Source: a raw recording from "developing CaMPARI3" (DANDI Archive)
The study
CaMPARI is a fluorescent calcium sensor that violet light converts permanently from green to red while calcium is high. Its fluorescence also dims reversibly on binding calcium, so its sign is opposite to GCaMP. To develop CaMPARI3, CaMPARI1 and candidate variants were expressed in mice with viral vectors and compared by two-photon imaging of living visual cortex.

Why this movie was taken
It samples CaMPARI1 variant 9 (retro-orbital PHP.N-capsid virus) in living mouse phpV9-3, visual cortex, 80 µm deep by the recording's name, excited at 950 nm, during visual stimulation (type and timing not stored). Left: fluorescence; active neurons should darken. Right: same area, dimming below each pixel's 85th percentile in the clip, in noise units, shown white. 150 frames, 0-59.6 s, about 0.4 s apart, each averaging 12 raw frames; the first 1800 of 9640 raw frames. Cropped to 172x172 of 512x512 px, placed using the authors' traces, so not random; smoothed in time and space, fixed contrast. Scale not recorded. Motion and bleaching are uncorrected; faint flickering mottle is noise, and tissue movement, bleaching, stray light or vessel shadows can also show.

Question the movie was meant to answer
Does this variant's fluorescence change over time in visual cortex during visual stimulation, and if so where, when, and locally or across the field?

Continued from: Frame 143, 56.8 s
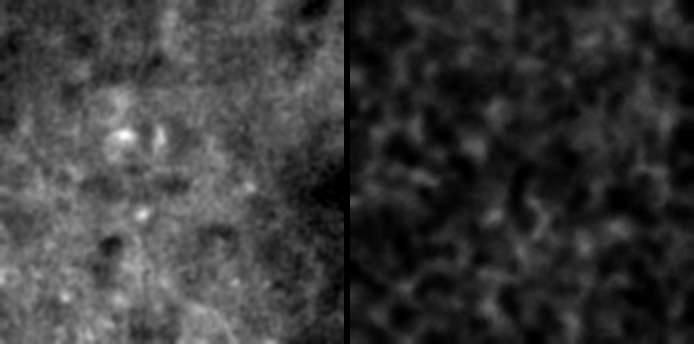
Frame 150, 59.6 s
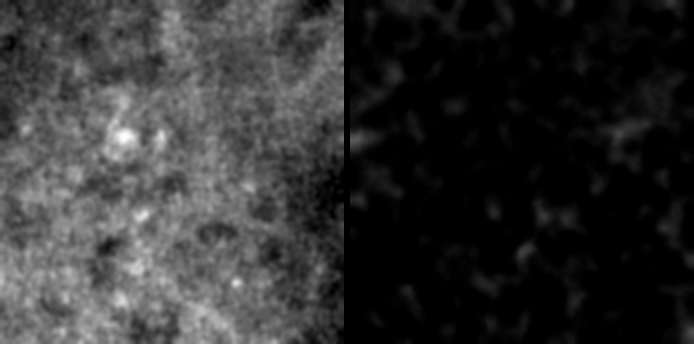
The neuropil settles back to the brightest state it has reached since about 20 s, probably with calcium low again in its dendrites and axons. The remaining broad dimming clears by about 58.4 s, and almost none registers through 59.6 s. The dips are therefore reversible, but the field is still about 15% below its level at 0.0 s, so the early loss was not recovered; since about 25 s the peaks between dips have hardly declined. The smaller dip that followed several large ones by about 4 s does not appear.

The bright soma-like body stays bright and compact without a new disc, so its neuron shows no further response. Dimming at the small bright profile, and a thin arc ending in a blob nearby, outlasts the mesh and then weakens. A process holding calcium is possible, but by 59.6 s a nearby gap is darker and flatter and the curved rim is blurred, so shifting depth is likelier. The mesh stays bright through this shift, so focus alone need not dim it.

Overall, the sensor dims field-wide about every 8 s, and two probable somata each dim clearly beyond the mesh once, the ring-shaped one after 12.8 s and the bright one near 55.6 s. Repeated visual drive is the likeliest rhythm, but without stored timing, light loss and movement remain open.

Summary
CaMPARI1 dims when calcium enters a neuron and binds its calmodulin domain, then recovers as calcium is cleared and leaves the sensor. Here it labels mainly neuropil, probably layer 1 or the border with layer 2, plus one bright probable soma and a fainter ring-shaped one beside it. The field lost about 15% of its fluorescence in the first 5 s, in steps, and never fully regained it: at 59.6 s it is still about 15% below 0.0 s.

On top of this, the neuropil dimmed by about 6–11% almost everywhere, with troughs near 13.2, 20.8, 28.8, 36.8, 44.8 and 55.2 s (the last after a first low at 53.2 s), and weaker dips at 24.0, 32.4 and 47.6 s. Most falls took one to two seconds; half-recovery took about 1.6 s or more and full recovery often 4 s. Shared input raising calcium in many dendrites and axons could do this. The ring-shaped soma dimmed up to 15% beyond the mesh at 13–15 s and the bright one about 9% beyond it near 55.6 s. Gaps and thin processes changed shape repeatedly, showing that tissue also shifted in depth.

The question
Largely answered. The variant's fluorescence clearly changes over time: field-wide dips recur about every 8 s. Most change is field-wide. The best local events are the ring-shaped soma at 13–15 s and the disc over the bright body at 55.2–56.4 s. The discs at 21.2–22.0 s and 45.2–47.6 s are no larger, relative to the mesh, than changes in patches without a cell.

The stimulus probably sets the rhythm. A separate recording from the same mouse, 160 µm deep, dims at nearly the same times after its start (13.6, 21.2, 29.2 and 37.2 s), and a bright cell there dims by about 30% from 12 to 14.4 s and again in the next three cycles. Published CaMPARI recordings used eight grating directions, each 4 s followed by 4 or 8 s of gray, five times (PMC9871923); an 8 s cycle would take 320 s, matching this recording's length. The dips scale with local brightness, so they are not stray light subtracted or added evenly. Stimulus timing is still missing, and blood absorption or movement locked to the stimulus could contribute, so calcium is likely but not proven.

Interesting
1. Blood could carry part of the field-wide dips. In other work, calcium-insensitive GFP also dimmed at grating onset in two-photon imaging of visual cortex, tracking vessel dilation, though with peaks typically ten times smaller than a calcium sensor's (PMC12119086). A spontaneous oscillation near 0.1 Hz fits poorly, because two recordings share the phase. The tissue also shifts sideways slightly, about a second after each dip. Confidence: moderate that dips are mainly calcium. Test with a calcium-insensitive fluorophore, labelled plasma and randomly timed stimuli.

2. Each probable soma responds clearly in one cycle, and a different one. If each cycle showed another grating direction, this could be direction tuning, while the neuropil pools many tunings and dims every time; neuropil responses to gratings are more reliable than somatic ones in other work (PMC5519560). Confidence: low to moderate, since each event is seen once and focus shifts. Test by averaging the five repeats in the full recording.

3. The early fluorescence loss did not reverse. The sensor may enter a long-lived dark state, a fraction may bleach quickly, or tissue may settle. Two other recordings that begin at their first frame also fade early, more strongly in this mouse. Confidence: moderate for the loss, low for its cause. Test by pausing illumination and varying laser power without stimulation.

